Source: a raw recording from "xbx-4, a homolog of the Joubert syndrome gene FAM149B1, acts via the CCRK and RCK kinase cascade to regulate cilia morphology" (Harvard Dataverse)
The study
The authors film GFP-tagged XBX-4 in sensory cilia of live C. elegans, in wild type and in dyf-18 mutants (DYF-18 is the worm's CCRK kinase), in amphid, phasmid and AWA neurons, for kymographs and particle velocity measurements.

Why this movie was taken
It is one of many recordings in that collection, here the head of a dyf-18 mutant at the amphid cilia. All recordings were deposited, including ones the authors did not use for kymographs, so particle movement should not be assumed. Grey is GFP::XBX-4, expressed from the xbx-4 promoter (promoter and tag order inferred from the file name); dendrites and tissue autofluorescence may also appear. Single plane, one channel (488 nm), 319 frames 0.301 s apart, 0 to 95.6 s; 512 x 512 px, 0.133 µm per pixel. No stimulus is recorded; age, immobilisation and body orientation are unknown. Display: light smoothing, fixed contrast with gamma 0.5 (brightest spots may clip), no bleach correction. The stack was probably motion-aligned, so shifting black edges and whole-image jumps or rotations can be artefacts.

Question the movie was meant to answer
Where is GFP::XBX-4 in the amphid cilia of a dyf-18 mutant, and do any particles move along them?

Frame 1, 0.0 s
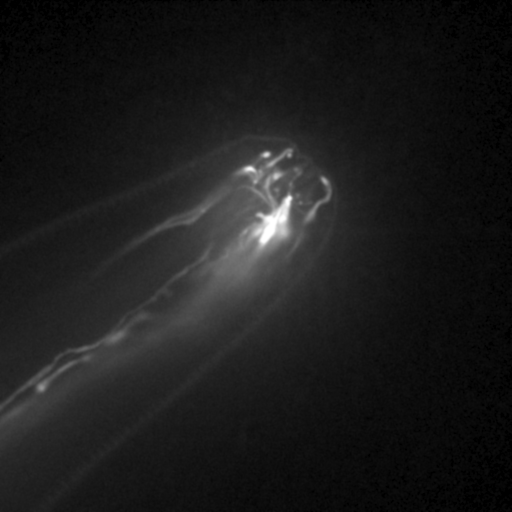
The sensory endings of a worm's head are held at the nose, each neuron sending a dendrite forward that ends in a cilium. On each side, the amphid bundles about a dozen such neurons. Channel cilia run together to the pore, while AWA, AWB and AWC cilia spread beneath the sheath. In worms, kinesin-II and OSM-3 carry intraflagellar transport (IFT) trains outward at roughly 0.5-1.3 µm/s, and dynein brings them back. DYF-18/CCRK acts with the kinase DYF-5 to restrain cilium length and regulate these motors. The experiment asks where XBX-4 sits without DYF-18, and whether it rides along cilia.

Here GFP::XBX-4 is most concentrated in a forward-tapering bundle about 7 µm long, probably amphid cilia with their bases, so losing DYF-18 does not exclude it from this ciliated region. Two curved processes and a short stub splay from the bundle, possibly wing-type or misshapen cilia. Signal also marks separate endings around the nose, probably labial or cephalic neurons, and thin dendrites behind them, so XBX-4 is not confined to cilia. The haze behind the bundle is probably out-of-focus dendrites. Saturated signal hides individual cilia and the base-cilium boundary, and one frame cannot reveal transport or a difference from wild type.

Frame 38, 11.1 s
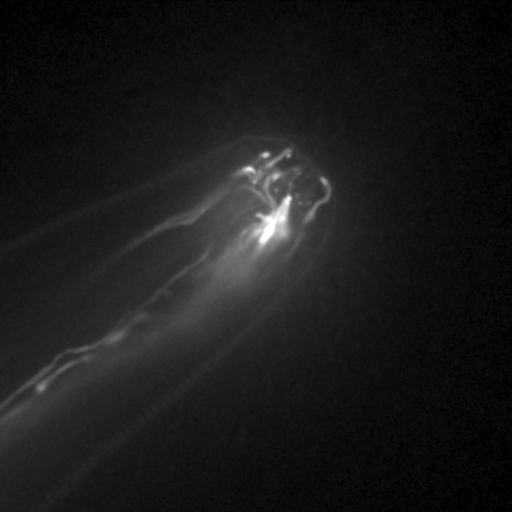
XBX-4 holds a steady distribution over these 11 s. The amphid bundle, its curved side processes and stub, and the separate endings at the nose keep their shape and relative brightness. No cilium visibly extends, retracts or bends, and no pool of XBX-4 visibly drains from the cilia into the dendrites or builds up at the tips. The small puncta beside the bundle tip and the bright bead on a dendrite far behind the nose also stay in place, so they look like stationary deposits or swellings rather than travelling cargo.

This stability does not rule out transport. An IFT train moving at 0.7 µm/s could cross the 7 µm bundle in about 10 s, and balanced outward and return traffic would leave the overall pattern unchanged. Most of the XBX-4 may instead be anchored or freely diffusing. The bundle is too bright and crowded to distinguish these, and no particle can be followed along the clearer, isolated processes either.

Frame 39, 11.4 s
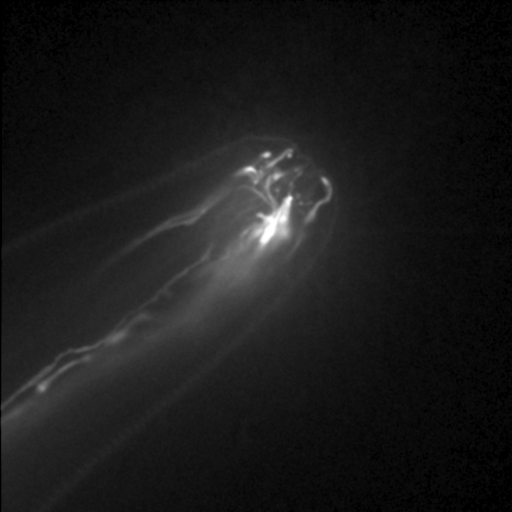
XBX-4 has not redistributed in this 0.3 s step. The amphid bundle, its splayed processes, the separate nose endings and the dendrites far behind them all jump by the same 0.13 µm and keep their spacing. After a slow drift of under 0.1 µm in the opposite direction, such an abrupt, uniform step is almost certainly an image-alignment correction, and neither head movement nor transport. It matters for the reading because an IFT train at 0.5-1.3 µm/s would advance only 0.15-0.4 µm in the same time, so movement along a cilium has to be judged relative to its neighbours. The puncta beside the bundle tip move with the surrounding endings, which again fits stationary deposits.

A faint strand between the thin dendrite and the base of the bundle looks slightly sharper, but its contrast varies as much from one frame to the next in the seconds around this step. It therefore shows no XBX-4 arriving. The strand does suggest that some of the haze behind the bundle comes from dendrites close to the focal plane.

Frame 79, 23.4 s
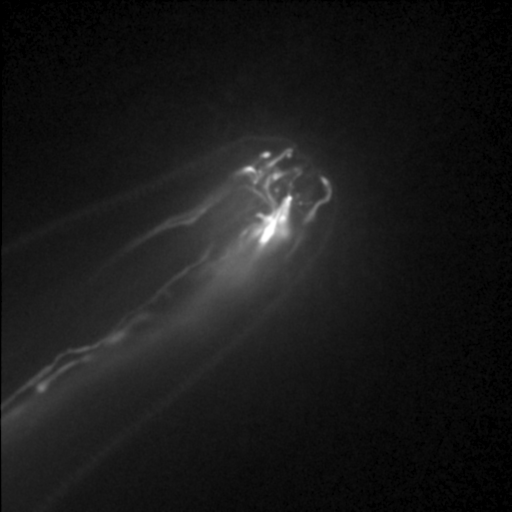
XBX-4 keeps the same distribution for another 12 s. The amphid bundle, its curved processes and stub, the nose endings and the bead on the far dendrite hold their shape and spacing, with no visible extension, retraction or tip accumulation. The puncta beside the bundle tip are still in place after about 23 s. A motor-driven particle at typical IFT speeds would have moved more than 10 µm if it ran without pausing, so these puncta are not steadily transported cargo.

The signal fades slightly in the bundle, dendrites and haze together, which fits photobleaching better than XBX-4 leaving the cilia. With less glare, a compact spot on the flank of the bundle stands out more clearly. It was already there and does not advance, so it may be a ciliary base or a local XBX-4 accumulation. The faint strand behind the bundle has blurred again, supporting a focus change. Brief or dim trains inside the crowded bundle remain possible.

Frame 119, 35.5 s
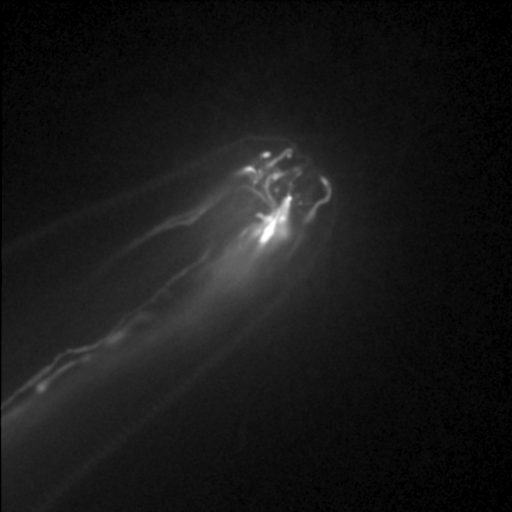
XBX-4 keeps the same steady distribution for another 12 s. It stays concentrated in the amphid bundle, and the compact spot on the bundle's flank has not advanced, which favours a fixed ciliary base or local accumulation over a moving train. The isolated curved ending across the nose keeps its brighter far end, with no bright spot seen to travel along it. The dendritic bead far behind the nose also stays put.

The cilia's unchanged shape says little about DYF-18's role in length control, because ciliary length is generally remodelled over minutes to hours, so any defect would already be built in.

The faint puncta beside the bundle tip dim in place, while a thin outline near the nose becomes slightly clearer. A small focus drift plus bleaching probably explains both. A steady pattern could still hide exchange of XBX-4 between cilium and dendrite; bleaching only the cilia and watching for recovery would test that.

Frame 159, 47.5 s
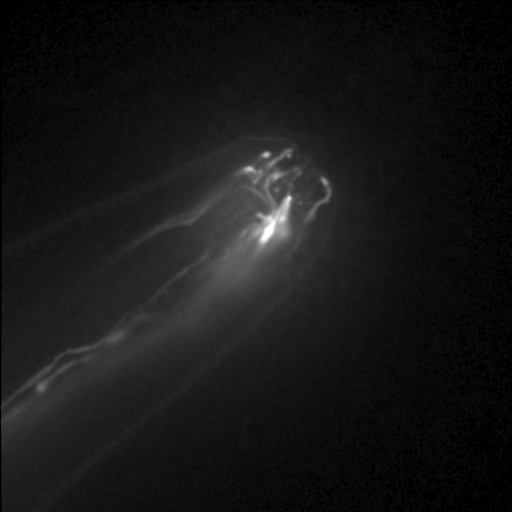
XBX-4 stays where it was for another 12 s: concentrated in the amphid bundle, with its flank spot, side processes and stub unchanged, and present in the separate nose endings and the dendrites. The flank spot, the puncta beside the bundle tip and the far dendritic bead still have not travelled, so these visible concentrations behave like anchored or slowly exchanging pools.

The dimming is no longer even. The rear of the isolated curved ending has lost about 44% of its peak signal since the start, against about 26% at its bright forward end and a similar loss in a dendrite. Bleaching alone should spare neither end, so the rear part is probably also slipping out of focus, although XBX-4 shifting within that ending would look similar. The thin dendrite behind the bundle flickers in sharpness at its forward end without net growth; its course suggests it supplies an amphid cilium.

The isolated curved ending is the best place to look for transport, and followed frame by frame it shows no spot moving at IFT speed in these 12 s. A spot about 10% brighter than the process should have been visible. Overlapping IFT trains could still be hidden in the bundle, and without wild type this stability cannot be attributed to loss of DYF-18.

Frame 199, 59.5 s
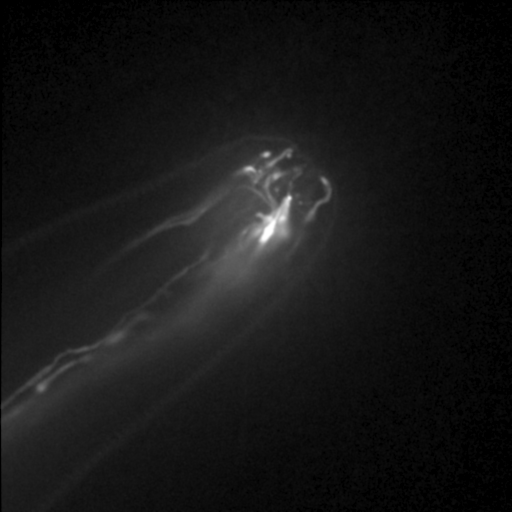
XBX-4 keeps its overall distribution for another 12 s, so the pattern has now held for about a minute. The amphid bundle, its flank spot, the side processes and the separate nose endings do not lengthen, fill or empty. At typical IFT speeds, a train could go out and back along a 7 µm cilium several times in a minute. Any XBX-4 traffic must therefore be nearly balanced, or most of the protein is retained or diffusing.

Inside the bundle there is one candidate for movement. From about 48.5 to 51.5 s a compact spot, only about 5% brighter than its surroundings, creeps roughly 0.5 µm forward along the flank toward the bundle tip, at about 0.2 µm/s. This is well below the 0.5-1.3 µm/s expected of worm kinesins. It could be XBX-4 carried slowly, but a tilted cilium sliding through the focal plane could look the same.

That caution is warranted because the focus jumps at about 57.5 s. Within one frame the flank spot and the rear of the isolated curved ending brighten by about 10%, while the forward end of that ending and a separate nose ending dim by 5-8%. A second faint punctum beside the bundle tip is also clearer by the end. Signal rising and falling at once in separate neurons fits a change of plane and not cargo arriving. Some of the fixed dots could be cilia crossing the focal plane nearly end-on; a z-stack would distinguish them. No particle moves along the isolated curved ending.

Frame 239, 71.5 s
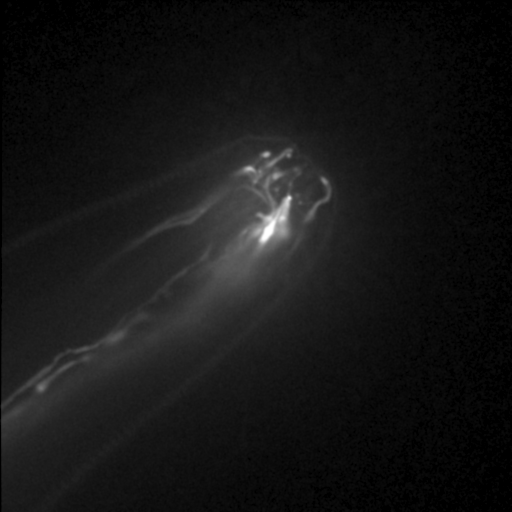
XBX-4 still shows no net redistribution after another 12 s: the amphid bundle, its flank spot and splayed processes, and the other nose endings keep their shape. In the first seconds, until about 62 s, a second faint brightening creeps forward along the same front flank of the bundle at about 0.3 µm/s and fades short of the tip. It retraces the stretch covered by the earlier spot just after the focus jumped. It could be another slow delivery of XBX-4, but a tilted cilium drifting through the focal plane again is at least as likely.

The isolated curved ending keeps its bright end without visibly filling or draining, and no particle moves along it. If that end is a ciliary tip, XBX-4 may be retained there, perhaps because its return is inefficient; in human cells lacking CCRK, the DYF-18 counterpart, IFT proteins accumulate at the tips of elongated cilia (PMC8500422). If it is the base, the same pattern would mean retention near the transition zone, or simply a thicker compartment. The ending's polarity is unclear here, so a transition-zone marker, with a wild-type comparison, would be needed to choose.

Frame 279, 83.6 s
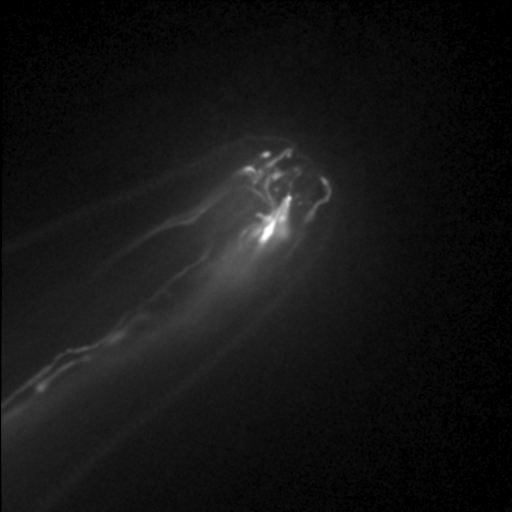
XBX-4 remains in the same places over another 12 s, with no net movement between the amphid bundle, the other nose endings and their dendrites. The bundle's flank spot and the bead on the far dendrite still do not travel, and the isolated curved ending shows no particle that can be followed. A looped strand flanking the bundle base looks slightly clearer, which fits a small focus change better than dendrite remodelling. The loop may be a dendritic ending or ciliary base that the haze had masked.

In other work, cells from people with FAM149B1 mutations have abnormally long cilia and accumulate IFT proteins, resembling defects in the CCRK kinase pathway. In worms, loss of DYF-18 also lengthens cilia, and XBX-4 is reported to regulate DYF-18 in several types of sensory neuron (PMC9391949), which places it upstream of the kinase. XBX-4's presence in apparent cilia here fits that order, because an upstream regulator need not depend on DYF-18 to enter. It does not prove the order, and localization alone cannot show that this XBX-4 is functional.

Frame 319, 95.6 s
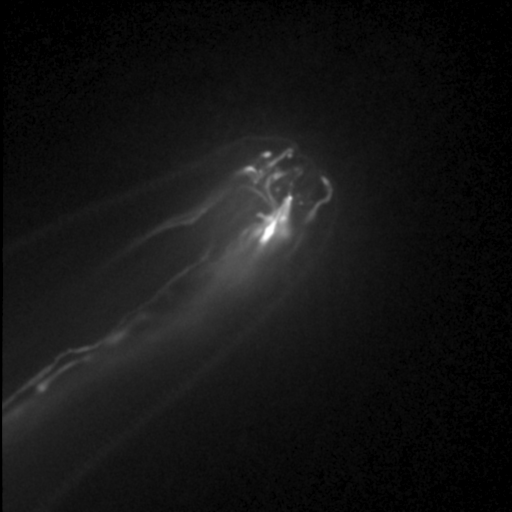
XBX-4 ends the recording, after about 96 s, where it began: most concentrated in the amphid bundle, with separate pools in the other nose endings and dendrites. The flank spot and the far dendritic bead have stayed within about 0.05 µm of their starting places relative to their surroundings, and the isolated curved ending keeps its bright end. Signal has fallen by about a third to almost a half in cilia, dendrites and haze alike, as bleaching would produce, with no pool emptying as another fills. The brief sideways jumps of the whole image between 84 and 91 s leave all spacings unchanged and come from alignment, not from the worm. The loop beside the bundle base looks fainter again, which fits a small change of focus.

The simplest reading is that apparent cilia without DYF-18 still hold a stable XBX-4 pool, probably retained or diffusing. In these last 12 s no particle moves along the isolated endings, and dim or overlapping trains inside the bundle remain possible. The inference that entry does not require DYF-18 depends on these being true cilia and on the allele removing DYF-18 function; a ciliary marker and matched wild-type kymographs would test whether its amount or transport changes.

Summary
Amphid neurons sense chemicals through cilia at the tips of long dendrites, and IFT motors supply and recycle proteins along those cilia. In this dyf-18 mutant, GFP::XBX-4 occupies a stable pattern. At 0.0 s it is most concentrated in a tapering bundle about 7 µm long, probably amphid cilia with their bases, with weaker pools in two curved processes, a short stub, separate nose endings and dendrites. At 11.4 s everything jumps together by 0.13 µm, an alignment step and not XBX-4 moving. Between 48.5 and 51.5 s a faint spot creeps about 0.5 µm toward the bundle tip at roughly 0.2 µm/s, and a similar one follows from about 57.5 to 62 s; both may be slow transport or a tilted cilium passing through focus. At 57.5 s the focus jumps, brightening some structures and dimming others. By 95.6 s the signal has faded by about a third to almost a half, probably by bleaching, but no cilium has visibly grown, shortened, filled or emptied. Most XBX-4 is therefore probably retained, diffusing, or exchanged in balance.

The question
The movie answers this partly. XBX-4 is in the probable amphid cilia and their bases, and also in other nose endings and dendrites; the frames at 0.0 and 95.6 s show the same pattern. Wild-type recordings from the same collection also show it concentrated in the amphid bundle, nose endings and dendrites, though brightness cannot be compared between movies. Without a ciliary or transition-zone marker, its position within each cilium remains uncertain. Followed at the full 0.3 s sampling, no particle moves at typical IFT speed along the isolated curved ending or the two curved processes, where a spot about 10% brighter than the process should have shown. The only candidates are the two faint, slow spots near the bundle tip, and focus drift could mimic them. Dimmer, brief or overlapping trains could be hidden, especially where the bundle is saturated. A steadier recording of single cilia, matched with wild type, is needed to test any effect of DYF-18.

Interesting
1. The isolated curved ending keeps a brighter forward end from 0.0 to 95.6 s. It is about 1.3 times as bright as the rear at the start, 1.7 times at 47.5 s and 1.4 times after the focus jump, so focus sets part of the contrast. If that end is a ciliary tip, XBX-4 may be retained there; otherwise it may mark a thicker region or a bend into focus. The brighter end is clear, its meaning uncertain. Tip and transition-zone markers, plus a volume dye, would separate these.

2. Two curved processes and a stub splay from the bundle. They could be normal wing-type cilia, neighbouring endings, or cilia misshapen without DYF-18. I am confident they persist, but not that they are mutant defects. Cell-specific membrane markers in wild type, mutant and rescued worms would tell.

3. A compact flank spot and a bead on a far dendrite stay within about 0.05 µm of their places for 96 s. The spot may be a ciliary base, and the bead a dendritic swelling or XBX-4 store. Their immobility is fairly certain, their identity is not. Basal-body, membrane and vesicle markers would identify them, and photobleaching would test whether their XBX-4 exchanges.

